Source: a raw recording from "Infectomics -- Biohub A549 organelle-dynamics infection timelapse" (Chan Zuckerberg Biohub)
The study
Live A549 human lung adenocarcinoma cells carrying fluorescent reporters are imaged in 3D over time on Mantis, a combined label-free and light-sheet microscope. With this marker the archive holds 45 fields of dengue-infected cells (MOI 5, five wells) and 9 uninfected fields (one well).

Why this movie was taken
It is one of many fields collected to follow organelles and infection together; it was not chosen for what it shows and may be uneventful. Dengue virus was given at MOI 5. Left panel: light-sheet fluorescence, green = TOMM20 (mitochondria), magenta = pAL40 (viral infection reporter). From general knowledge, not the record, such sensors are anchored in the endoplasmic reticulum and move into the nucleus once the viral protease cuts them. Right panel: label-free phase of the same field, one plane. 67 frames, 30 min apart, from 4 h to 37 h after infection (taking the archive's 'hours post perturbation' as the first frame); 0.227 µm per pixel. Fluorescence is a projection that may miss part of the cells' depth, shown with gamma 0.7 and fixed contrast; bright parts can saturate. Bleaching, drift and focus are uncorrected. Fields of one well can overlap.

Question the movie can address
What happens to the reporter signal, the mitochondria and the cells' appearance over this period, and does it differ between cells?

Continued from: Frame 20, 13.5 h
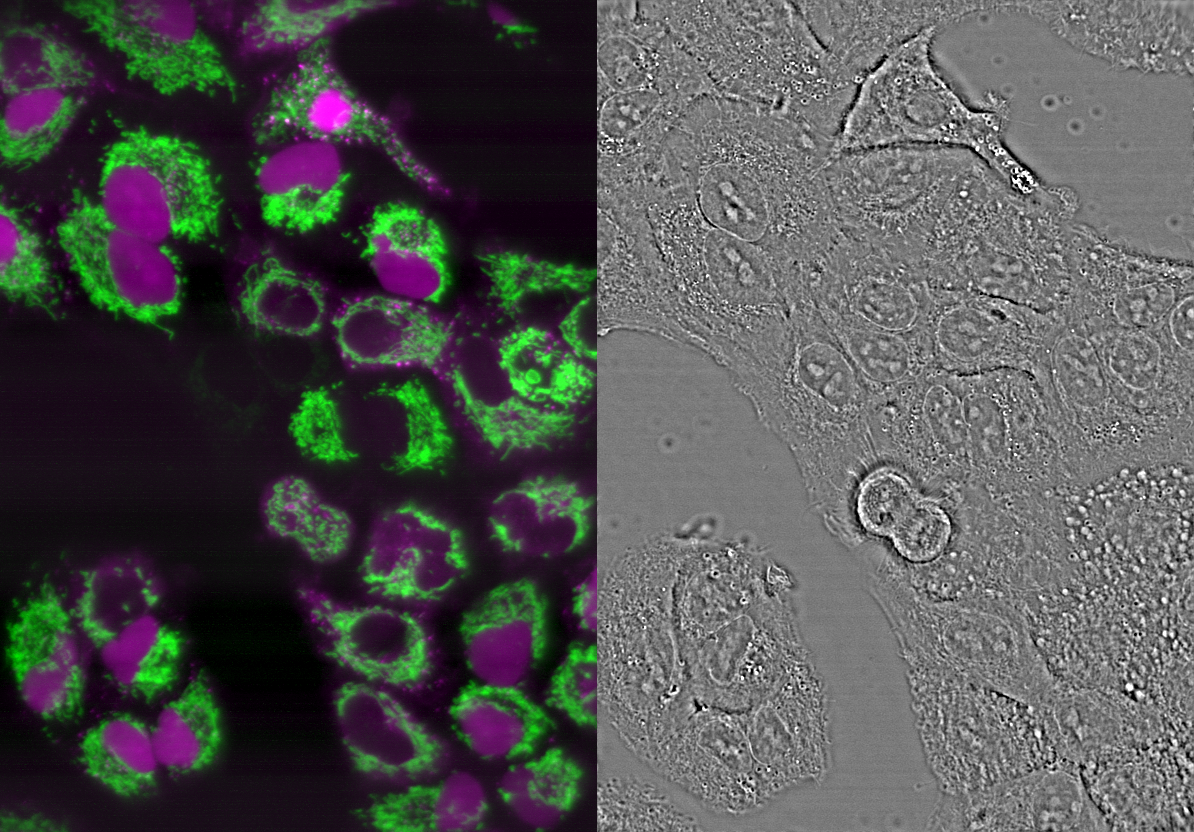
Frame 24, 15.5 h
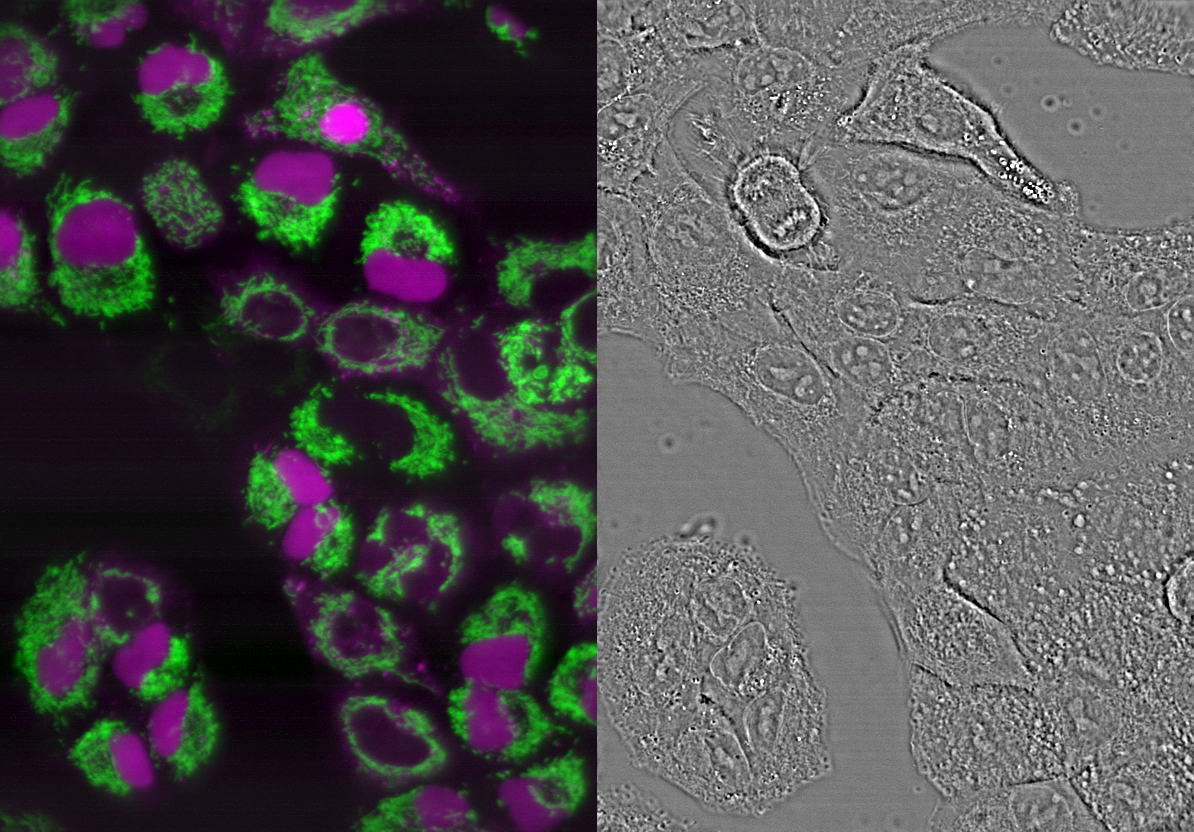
Reporter-positive cells keep dividing, and the re-import test set up at 13.5 h comes out positive. The lower-edge pair separates by 14.0 h with reporter already returning to both nuclei amid cytoplasmic puncta, then both nuclei fill smoothly by 15.0 h as the daughters flatten. Cleaved, soluble reporter was probably inherited and re-imported, so its mitotic loss was not clearance of infection.

The upper cell of the large pair repeats the sequence. At 15.0 h it contracts, its nuclear reporter fades and its mitochondria disperse, probably as the nuclear envelope opens; its neighbour stays bright, arguing against bleaching or focus. By 15.5 h it is rounded, with two separated chromosome bands in anaphase and mitochondria as short tubules. A cell near the top also divides, and a daughter fills its nucleus with reporter.

In the lower island, a reporter-dark cell contracts and its mitochondrial ring loosens at 15.5 h, possibly entering mitosis. The small-nucleus neighbours remain dark, and positive interphase cells keep dense tubular networks.

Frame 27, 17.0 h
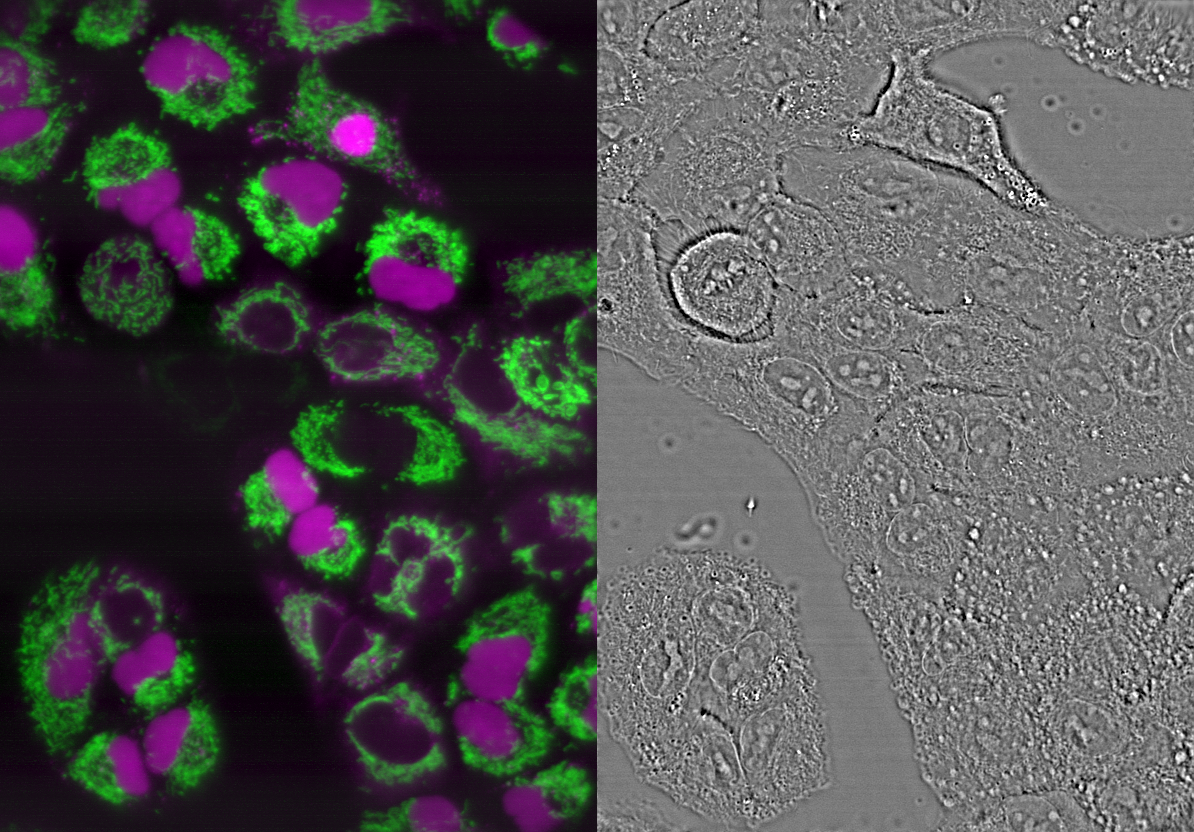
The reporter-positive cells keep cycling, and a reporter-dark division now serves as an internal control. The upper cell of the large pair finishes dividing by 16.0 h. Its daughters already hold nuclear reporter, with some mitochondria still overlying their nuclei. By 16.5 h the nuclei are smoothly filled and face each other, with tubules rebuilt in caps on the far sides, so re-import took less than 30 min.

The lower cell of that pair follows. Its mitochondria spread outward at 16.5 h, and by 17.0 h it is a refractile sphere on retraction fibres with its bright nuclear oval gone and mitochondria in short pieces, probably prometaphase or metaphase.

In the lower island, the reporter-dark cell suspected of entering mitosis is furrowed at 16.0 h. Its daughters flatten by 17.0 h with nuclei still dark and reporter in the cytoplasm. Mitosis alone therefore does not load nuclei with reporter, which supports prior cleavage in the positive cells. Positive interphase cells still show no obvious mitochondrial fragmentation.

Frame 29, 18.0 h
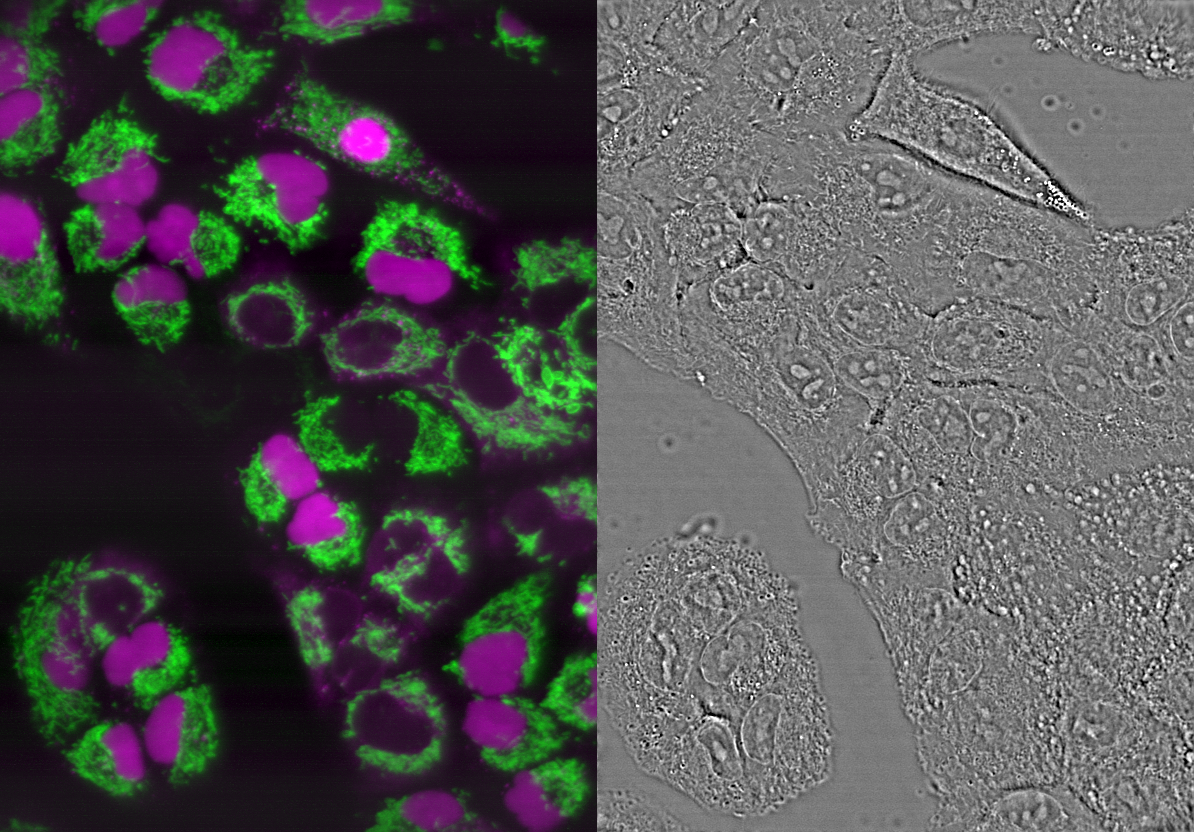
The second cell of the large reporter-positive pair completes mitosis, so both cells have now divided after their nuclei filled with reporter. By 17.5 h it is two rounded daughters pressed together, with faint reporter over their centres and short mitochondrial pieces spread throughout. By 18.0 h they have flattened, reporter fills both nuclei smoothly, and longer tubules are gathered on one side of each nucleus, with a few threads still crossing it. As in its neighbour, most of the recovery takes about 30 min, which fits import of already cleaved, soluble reporter through rebuilt nuclear envelopes rather than new cleavage. Infection, if the signal reports it, is probably being passed on by division as well as by new virus.

The spindly cell draws out again into a long, vesicle-rich tail, where reporter puncta persist despite its very bright nucleus. The small-nucleus neighbours and the daughters of the reporter-dark division keep dark nuclei, so division has not changed which lineages are positive.

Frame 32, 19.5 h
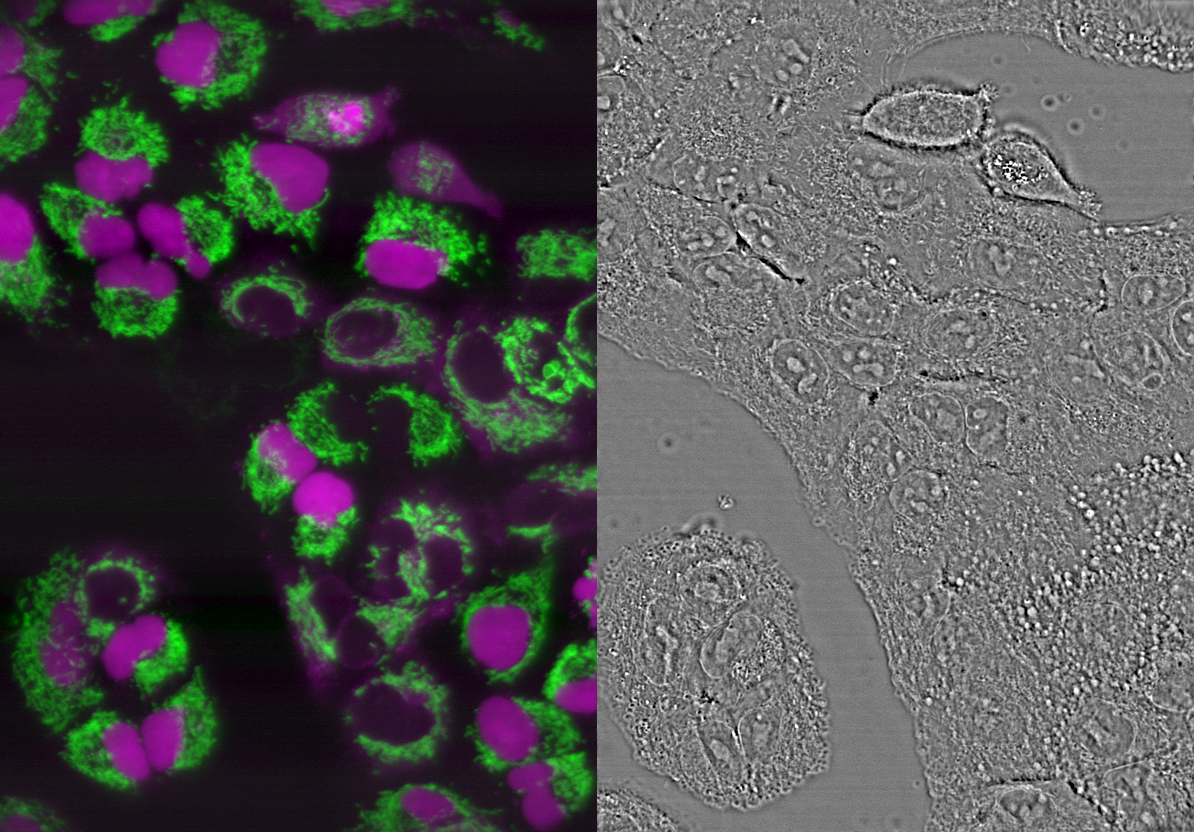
The spindly edge cell, which held the brightest nuclear reporter in the field, now divides, so even the strongest signal here has not blocked mitosis. At 18.5 h its nucleus dims while reporter floods the still-elongated cytoplasm. The reporter is therefore redistributing, most likely because the nuclear envelope is becoming leaky at mitotic entry. By 19.0 h the cell is a sphere with retraction fibres along its old tail, diffuse reporter and scattered short mitochondria. By 19.5 h it is two daughters, which argues against dying or infection-driven nuclear rupture.

The daughters start unequal: the left one already has a patchy, bright nuclear region, while the right one shows only diffuse reporter. Re-import is probably slower in the right cell, though depth could hide its nucleus. The right daughter also inherits most of the refractile vesicles and tapers along the former tail.

Elsewhere, the lower-island reporter-dark daughters stay dark, and positive interphase cells keep dense tubular networks.

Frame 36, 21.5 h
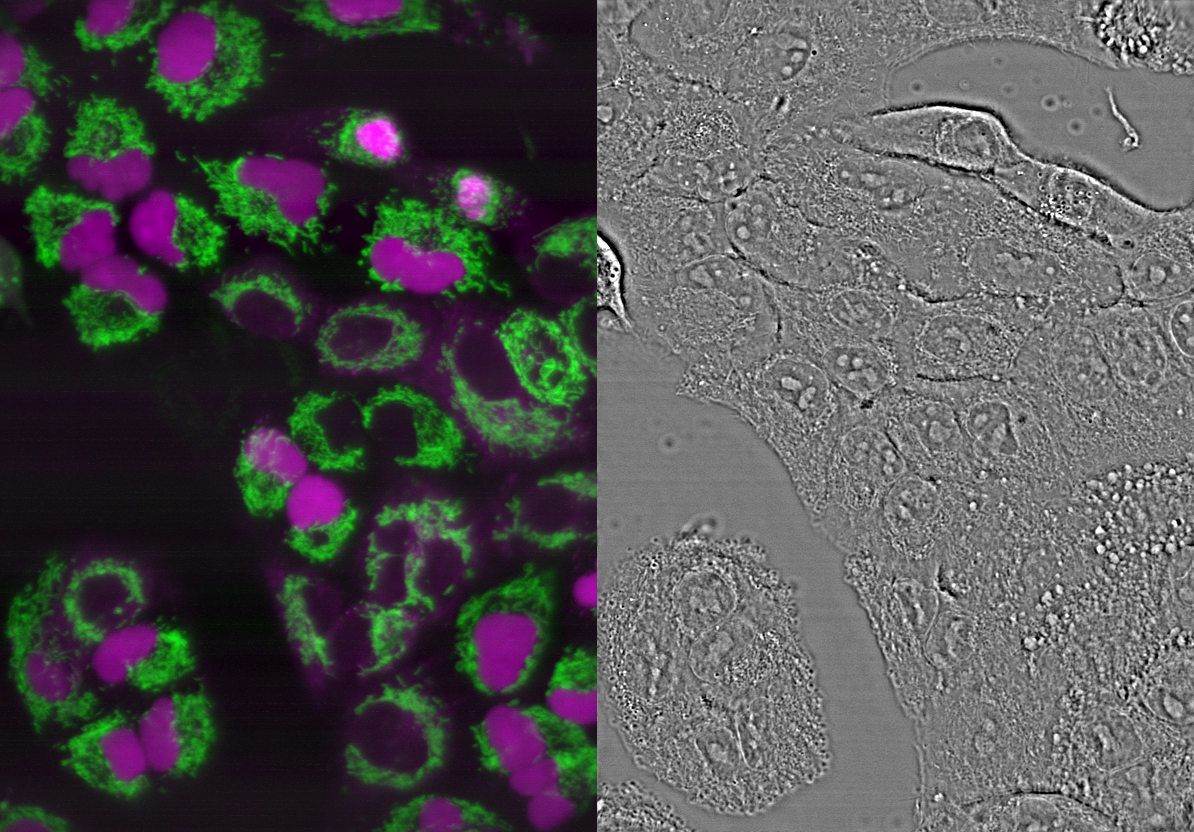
The spindly cell's daughters finish reloading their nuclei with reporter, but much more slowly than earlier daughters, which took about 30 min. The left nucleus becomes compact and very bright by 21.0 to 21.5 h. The right one lags, with a small nuclear patch at 20.0 h that grows as the cytoplasmic haze fades, supporting delayed import at 19.5 h rather than a nucleus missing from one daughter. Both cells flatten and draw out again, with short, sparse mitochondria around their nuclei. A large pool of cleaved reporter or slow respreading could explain the delay.

Two cells at the field margins, both reporter-positive, may be the first to die. The one beside the upper island contracts into a lumpy mass at 21.0 h, then by 21.5 h has lost its nuclear signal and shows only diffuse TOMM20. Another near the top right still has a filled nucleus at 21.0 h, then at 21.5 h is a ball of refractile granules with a diffuse smear of reporter and little TOMM20. Mitosis remains possible, since both are cut off.

Other positive cells keep tubular networks; several nuclei are indented where mitochondria pack beside them. Reporter-dark neighbours stay dark.

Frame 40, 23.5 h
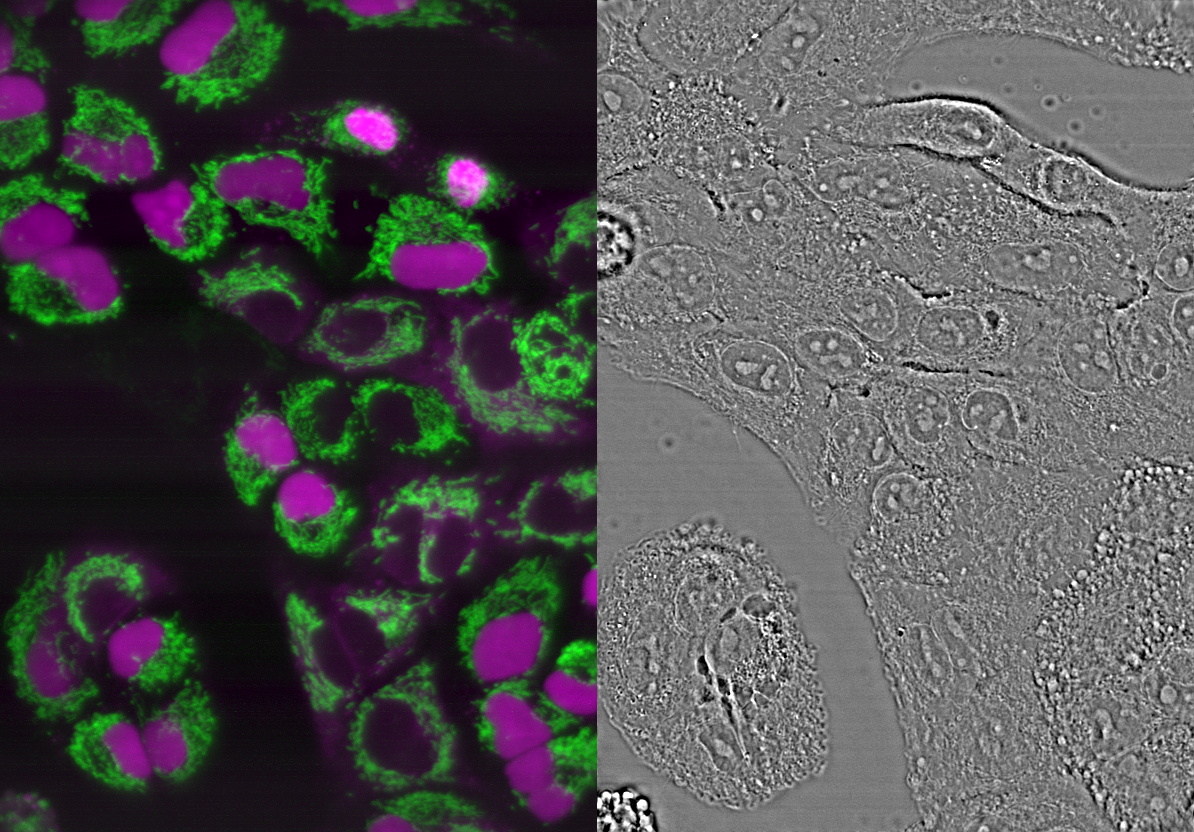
Most of the epithelium has settled into interphase: no interior cell visibly divides here, reporter-positive nuclei stay filled, and their mitochondria remain tubular. The spindly cell's right daughter completes its slow reload, its patchy nucleus becoming compact, bright and more uniform by 23.5 h. The reporter-dark neighbours keep dark nuclei, so adjacent cells still differ sharply.

Death now looks likelier at the field margins. The contracted cell beside the upper island remains a lumpy, rounded mass two hours on, far longer than the mitoses seen earlier. The cell near the top right loses its compact granular outline by 22.5 h, but neither its filled nucleus nor its TOMM20 returns and no daughters appear, so it has more likely broken up or detached than divided. At the lower-left margin another cell turns into a blebbed mass by 22.0 h and stays so, with only hazy TOMM20 and faint reporter in view at 23.5 h, probably apoptosis.

In the small colony, dark, rough seams appear from 22.5 h and become long clefts between cells, probably junctions loosening or membranes folding; a viral cause is unproven.

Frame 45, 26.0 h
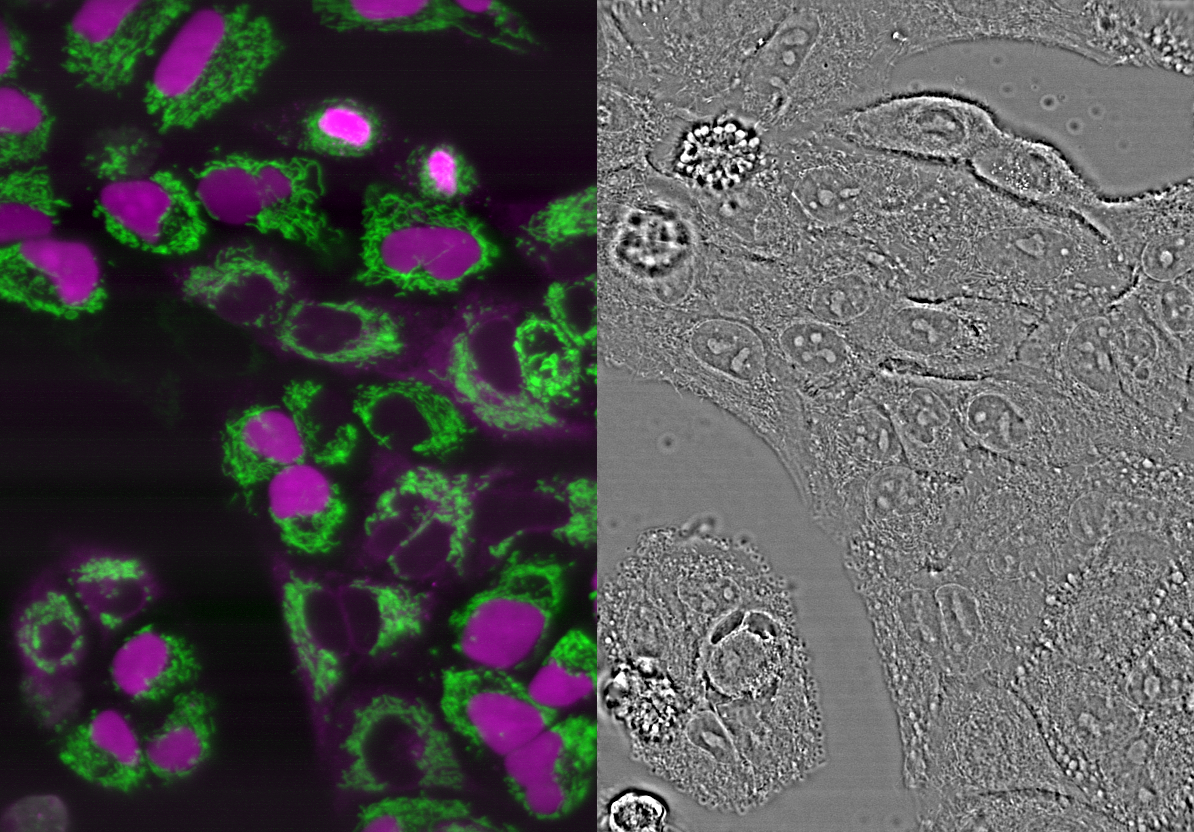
Death now reaches cells fully in view, and both are reporter-positive. In the small colony, the left-hand cell collapses by 24.0 h to a shrunken body with large blebs and a small patch of reporter. By 24.5 h it is a granular mass with only faint haze, and it never respreads, so this is probably apoptosis. In the upper island, a positive cell keeps a filled, lobed nucleus and dense mitochondrial network through 25.0 h, then is a blebbed cluster by 25.5 h, losing nuclear reporter and most TOMM20 by 26.0 h. Leakage or degradation could explain the loss, though rounding out of the imaged depth could contribute. No earlier mitochondrial fragmentation is evident.

Beside the colony's dying cell, a reporter-dark cell rounds with a metaphase-like plate at 24.0 h and becomes two daughters by 24.5 h, which rebuild mitochondrial rings around dark nuclei. Most other positive cells remain intact, so infection may promote death, but two cells cannot prove it.

